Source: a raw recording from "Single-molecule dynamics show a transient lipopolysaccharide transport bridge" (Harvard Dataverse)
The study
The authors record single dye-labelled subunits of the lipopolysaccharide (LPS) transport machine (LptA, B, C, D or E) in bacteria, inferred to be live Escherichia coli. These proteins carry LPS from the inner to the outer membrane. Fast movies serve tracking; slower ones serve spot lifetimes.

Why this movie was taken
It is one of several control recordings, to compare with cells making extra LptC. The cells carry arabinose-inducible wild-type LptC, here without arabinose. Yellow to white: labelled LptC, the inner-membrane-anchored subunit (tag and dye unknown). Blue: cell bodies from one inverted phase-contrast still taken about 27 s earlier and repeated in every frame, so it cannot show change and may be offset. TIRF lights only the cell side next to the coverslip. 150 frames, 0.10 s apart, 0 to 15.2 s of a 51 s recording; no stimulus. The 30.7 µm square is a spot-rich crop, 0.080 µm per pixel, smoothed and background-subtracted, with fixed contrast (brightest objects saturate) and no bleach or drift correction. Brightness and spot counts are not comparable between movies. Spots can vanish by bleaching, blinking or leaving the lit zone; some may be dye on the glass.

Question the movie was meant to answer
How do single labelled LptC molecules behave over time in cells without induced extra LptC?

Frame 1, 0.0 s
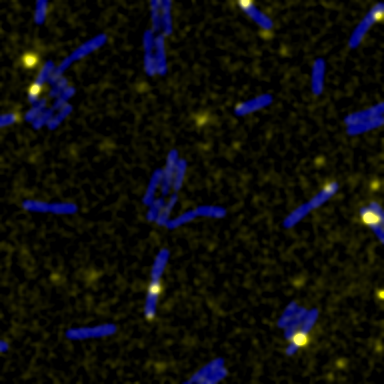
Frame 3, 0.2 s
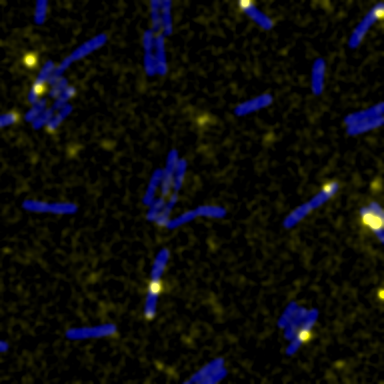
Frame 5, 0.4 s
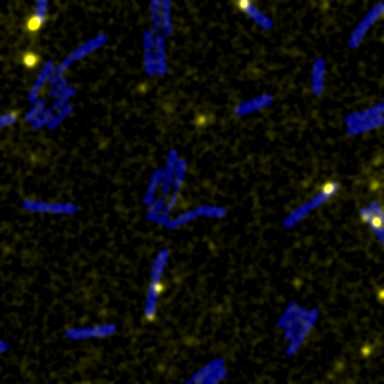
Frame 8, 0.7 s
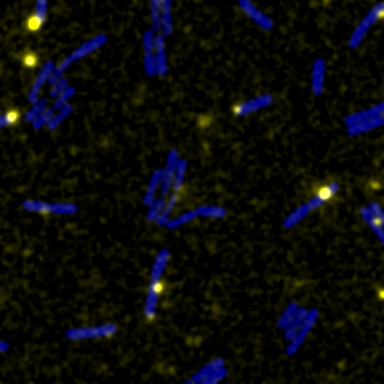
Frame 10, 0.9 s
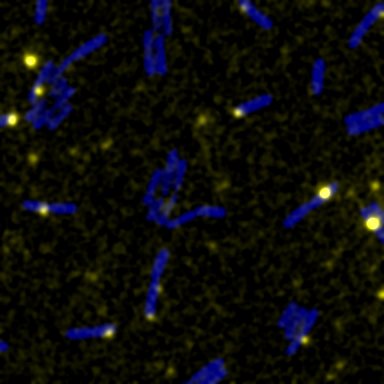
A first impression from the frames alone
LptC signals stand still, then move while still bright. On three cells a signal holds within about 0.05-0.2 µm for about half a second to a second, then shifts roughly 0.4-0.5 µm without first going dark. Loss of dye cannot explain an ending of this kind, so these endings are more informative than disappearances. They could be release from short-lived bridges (inference), which would mean LptC exchanges rather than staying built in. Pauses or local trapping in the inner membrane, or a second dye lighting up beside the first (likely to matter for the oblique rod, which brightened as it shifted), could look the same.

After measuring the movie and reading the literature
LptC spots sometimes pause, then move while bright
Glowing LptC spots in bacteria sometimes pause and then slide away while still lit, but only one of the three picked examples keeps a fairly steady brightness and none is clearly beyond random wandering, and nothing here shows that a transport bridge came apart.

The decisive tests for bridge release, a non-Lpt membrane protein, LptA depletion or a labelled bridge partner, cannot be run on these files. What follows concerns motion only.

LptC is the inner-membrane anchor of the LPS transport bridge. If a labelled LptC stops, waits and moves off while still bright, bleaching cannot explain the end of the wait. All three cited spots do hold and then shift. The oblique-rod spot holds for 0.5 s and shifts 0.48 µm; the upper-right spot holds for 0.5 s and shifts 0.39 µm; the polar spot holds for 1.1 s and shifts about 0.3 µm. Drift is excluded. In two of three, brightness changes strongly at the shift, as a second dye would give. The third was already moving before its pause and fades one frame later.

By a fixed rule the main movie has 5 hold-then-shift events in 47 tracks, 2 of 5 at steady brightness; one-state diffusion gives 2.5 (p=0.087). Over six movies it is 34 against 25.9 (p=0.053), with 17 of 34 steady. Single-track change-point tests on the cited cases give p=0.087, 0.30 and 0.026 before correction. The cited cases are therefore not shown to exceed chance, though the count had little power.

A more sensitive test does find mobility changes in the pool: 29-30 of 200 tracks against 14.3 expected (p=0.001), or 17 of 144 against 9.9 (p=0.019) without the strongest movie. The excess survives removal of neighbours and brightness changes (22 of 127 against 10.6) and a simulation of projection from a curved rod. It is missing in two of three induced movies. In the main movie itself, steady-brightness tracks give only 3 of 22, so this movie adds little. Step-size memory was absent in four of six movies.

Processing matters: these are 15 s spot-rich crops, smoothed and saturating, with 0.1 s exposures that blur motion. Cropping selects busy cells, which favours overlap and handover. Masked fits and motion blur in the simulation address saturation and averaging; unresolved overlaps remain possible.

One track in 200 is a good candidate: 2.5 s held, then mobile, leaving at unchanged brightness, though dimming briefly soon after. It lies in an induced movie. Its anchor is unknown: PBP1b has bound states of about 0.5 s in E. coli, the nearest opened result, and TonB is confined. A transient bridge is already the source's title; its text could not be read. New here, at most, is one LptC example of a known kind of switching.

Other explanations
1. LptC released from a short-lived Lpt bridge: about 20% for B, lower for A and C (inference). For: the bridge is described as transient (dataset title); B moves while bright. Against: event count not above one-state in any movie; no partner label; the strongest track is in cells with extra LptC, where a labelled copy should less often sit in a bridge (inference). In favour again, weakly: the change-point excess is seen in the 3 uninduced movies and 1 of 3 induced ones, but contrast and spot density differ, so this is not a fair comparison.
2. Second dye or handover: about 60-70% for A and C, about 15% for B. 17 of 34 pooled events fail the steady-brightness criterion. The strong induced candidate at (278,288) drops to about half at its change and has neighbours.
3. Non-specific trapping in the inner membrane or at the cell wall: not separable from bridge binding here. TonB and PBP1b are confined or pause in E. coli.
4. Drift or cell movement: rejected; static-spot jitter 0.3-0.4 px, common step 0.13-0.34 px.
5. Projection of a curved cell: simulated and insufficient for the pooled excess, but not excluded for the polar case C alone.
6. Dye on glass: 14 of 47 long main-movie tracks are effectively immobile; it does not explain a spot that later moves on a cell.

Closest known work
Nearest opened: PMC9997658, ExTrack (passages read): E. coli envelope proteins in TIRF switch between immobile and diffusive states, with a PBP1b bound state of about 0.5 s. Same kind of event and time scale; differs in protein, 25 ms frames and thousands of tracks. Left as new: only that the protein is LptC.
PMC10842706 (source): tried, not openable. Its title states that the bridge is transient; within-track switching not checked.
PMC12498426 (passages read): cites the source paper for LPS binding stabilising the bridge and extending its lifetime. In-vitro NMR, no tracks.
PMC5147803 (passages read): TonB and FepA confined in E. coli membranes. Same: an inner-membrane protein held within about 0.27 µm, possibly by peptidoglycan. No Lpt.
PMC8727689 (not opened, abstract start only): LPS-dependent Lpt complex stability; biochemical, no tracking.

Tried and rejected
Drift: rejected.
Step-size memory (autocorrelation): no excess at lags 2-3 in main, other3, other5 or other6. Isolated borderline values elsewhere (other6 lag 3 p=0.08, other5 lag 4 p=0.05). Significant in other8, but mainly through three tracks, and lost when only bright isolated localisations are kept (16 tracks, p=0.1); other2 p=0.003-0.02 on 5-8 tracks. Lag 1 was discarded because neighbouring steps share a localisation error.
Power: two-state simulation detected 27-50% of the time by autocorrelation and 7-22% by event count in the main movie.
A check's single simulation (6.5% against 14.5%) was replaced by 852 simulations.
No main-movie track reached change-point p<0.001; its one p<0.01 track slows down rather than speeds up and halves in brightness.
Steady-brightness filter in the main movie leaves 3 of 22 change-point hits, so the main-movie excess largely goes with brightness changes.
Induced versus uninduced rates: not claimed. Hidden Markov segmentation: not run.

